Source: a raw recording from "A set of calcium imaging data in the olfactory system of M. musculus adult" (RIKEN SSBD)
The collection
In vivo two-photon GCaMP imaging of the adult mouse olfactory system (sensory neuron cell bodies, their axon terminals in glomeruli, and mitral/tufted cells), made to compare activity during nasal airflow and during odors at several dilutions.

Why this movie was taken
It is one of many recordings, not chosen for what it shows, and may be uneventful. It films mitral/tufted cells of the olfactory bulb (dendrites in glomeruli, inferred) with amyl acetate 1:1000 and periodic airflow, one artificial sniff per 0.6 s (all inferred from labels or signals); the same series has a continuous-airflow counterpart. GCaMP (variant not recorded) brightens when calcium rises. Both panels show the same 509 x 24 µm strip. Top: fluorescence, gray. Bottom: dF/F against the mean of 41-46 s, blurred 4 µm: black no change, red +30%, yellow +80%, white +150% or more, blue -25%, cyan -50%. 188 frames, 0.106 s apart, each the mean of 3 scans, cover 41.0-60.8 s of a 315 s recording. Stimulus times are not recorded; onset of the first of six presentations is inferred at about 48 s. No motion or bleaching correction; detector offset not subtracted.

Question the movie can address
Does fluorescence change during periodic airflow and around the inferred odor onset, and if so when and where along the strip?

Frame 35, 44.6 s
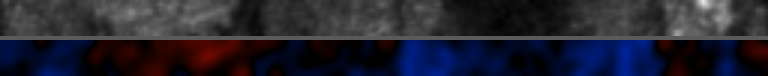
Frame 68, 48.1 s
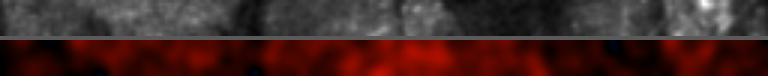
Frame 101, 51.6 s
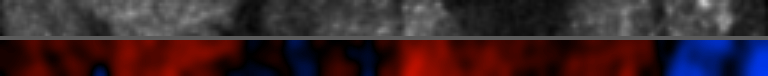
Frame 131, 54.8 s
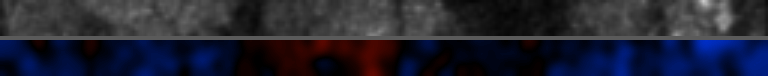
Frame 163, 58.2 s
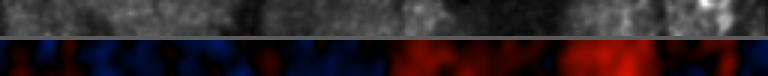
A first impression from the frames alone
Odor response is followed by a flat calcium floor with no sniff rhythm, ended by an abrupt return. Seen: after peaking at least 140% above its mean, the middle glomerulus falls to about 25% below and stays flat from about 50.7 to 51.2 s, then returns to its mean within about 0.2 s. Over the same interval the kymograph through the bright right-hand neuropil, also undershooting, still shows two deeper bands roughly 0.6 s apart. Loss of rhythm is therefore specific to a glomerulus. Inference: tuft calcium may reach a floor because sensory release or firing is fully shut off (presynaptic GABA-B inhibition, sensory adaptation or depolarization block, after-hyperpolarization). The sudden exit resembles release by the next effective airflow pulse rather than a slow exponential recovery. A fluorescence floor of the indicator could also flatten the rhythm.

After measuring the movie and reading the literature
After odor, one glomerulus skips a sniff beat
After one strong odor response, the calcium signal in one olfactory glomerulus sank to a flat low level and missed one beat of the sniff rhythm, then climbed back to baseline in about 0.2 s, while less excited neighboring areas kept the beat.

This rests on one odor presentation in one glomerulus; the decisive repeats (presentations 2-6) are not in the files, and mechanism is untested.

What is seen is clear. The middle glomerulus follows the 0.6 s airflow rhythm before odor. After a response near +300% (gray panel) it falls below any pre-odor trough and stays flat for about 0.6 s, with a range of 4 over frames 92-97 against at least 30 in all 66 pre-odor windows. Its three thirds agree, and color decoding agrees. Averaging three scans into 0.106 s frames and the 4 µm blur cannot erase a rhythm that the same processing preserves in neighbors. Display contrast exaggerates depth, not flatness. Motion and clipping are negligible. A narrow single-plane strip cannot show what happens elsewhere in the glomerulus.

The loss is not unique. In 13 of 38 columns the range falls below every pre-odor window, and in 8 by more than half: seven columns of this glomerulus and one at the edge patch. Rhythm gain after odor falls with odor response size, more closely than with undershoot depth. Area Q, moderately excited, keeps its rhythm; area L loses some without undershooting.

The return is no steeper than a normal sniff upstroke. It comes 0.20 s ahead of the usual phase, which I first took as possible phase-advanced re-entry. A test went against that: smooth recoveries containing no rhythm, and the continuous-airflow trace itself, give leads of similar size in the same fit. The phase claim is withdrawn to a 10% possibility.

Continuous airflow supplies the main constraint. There the same glomerulus undershoots and returns to zero 1.44 s after its second peak, against 1.48 s with pulses. Undershoot and return therefore need no airflow pulse, which weakens the reader's 'next effective pulse' reading. Recovery was smoother there, and no flat floor appeared.

I favor an undershoot reaching a calcium or indicator minimum on which a weakened rhythm does not show. Against a rhythm-free account, weak rhythm still improves the fit and no-rhythm simulations miss part of the later sequence. Reduced sensory release would fit the graded loss and published glutamate imaging (PMC8059884, the nearest paper opened), but inhibition and indicator nonlinearity remain open.

Suppression and sniff-locking of glomeruli are known. What is left is a single missed beat at a flat floor, whose recurrence at a fixed or a variable airflow phase in presentations 2-6 would tell phase-linked release from clipped recovery. The likely source paper could not be read.

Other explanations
Contributors can coexist; figures are not exclusive.

1. Indicator floor. For: flatness and the clipped fit. Against: R oscillates at about -40 (its Fmin is unknown), and M's rhythm stays weak after return to baseline. 45% as contributor. Needed test: known Fmin or a lower-affinity indicator; cannot be run.

2. Reduced sensory drive. For: rhythm loss scales with response size and M stays at 0.2-0.6 of baseline to at least 55 s; print links suppression to less glutamate (PMC8059884). Against: nothing direct. 40%. Needed test: glutamate imaging; cannot be run.

3. Inhibition or after-hyperpolarization. For: follows the largest responses. Against: in PMC3432043 hyperpolarized M/T cells show membrane oscillation more often, though calcium need not follow voltage. 25%. Needed test: GABA receptor block or voltage; cannot be run.

4. Release by the next airflow pulse. For: exit has sniff-like steepness; M's first odor rise was also early by 0.14 s. Against: recovery takes the same time without pulses, and the rise comes while neighbors are at trough. 15%.

5. True phase-advanced re-entry. For: best fit uses lag -0.24 s; lags return to zero over 2 s. Against: rhythm-free recovery fakes the first lead, and a 0.2-gain unshifted rhythm on clipped recovery gives 0.13-0.19 s. 10%.

6. Depolarization block: no evidence, under 5%. 7. Motion, clipping or repeated frames: under 3%.

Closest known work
NEAREST, PMC8059884 (opened, passages): glutamate and M/T calcium in single glomeruli; suppressive M/T calcium responses nearly always accompany reduced glutamate; 3.5% of glomerulus-odor glutamate pairs are biphasic. Same: glomerular suppression imaged with inhalation-linked signals. Differs: no flat post-response floor with a missed beat in the passages read.

PMC6597857 (opened, passages): artificial inhalation, GCaMP6f; detecting suppression depends on baseline activity. Differs: 0.25 Hz, inhalation averages.

PMC7378796 (opened, passages): sniff-locked calcium in OSN terminals and M/T cells. Differs: no post-odor rhythm loss in passages read.

PMC3432043 (opened, passages): M/T respiratory membrane oscillation depends on excitability. Differs: current injection, not odor aftermath.

PMC3610170 (opened, passages): GCaMP2 M/T responses predicted from sniff kernels with habituation.

PMC6397952, PMC5719977, PMC4672005, PMC5179112 (opened, passages): concentration change, background adaptation, sniff adaptation, respiratory gating; event not found in passages read.

Iwata 2017: not available.

LEFT AS NEW: only the description of one glomerulus missing one airflow beat at a flat floor.

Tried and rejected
Phase advance as a finding: withdrawn, because simulated rhythm-free recoveries and the continuous trace fake it. Loss exclusive to M: rejected, the edge column shares it. Undershoot as the sole cause of rhythm loss: not supported, response size tracks better. Exit steeper than a sniff upstroke: rejected. Normal-phase full rhythm on the recovery: rejected. Color-stop artefact at -25%: rejected by the gray panel. Motion, clipping, repeated frames: rejected. Checks were code errors, rerun; a check output was cut and completed in 34. Searches found no printed match.

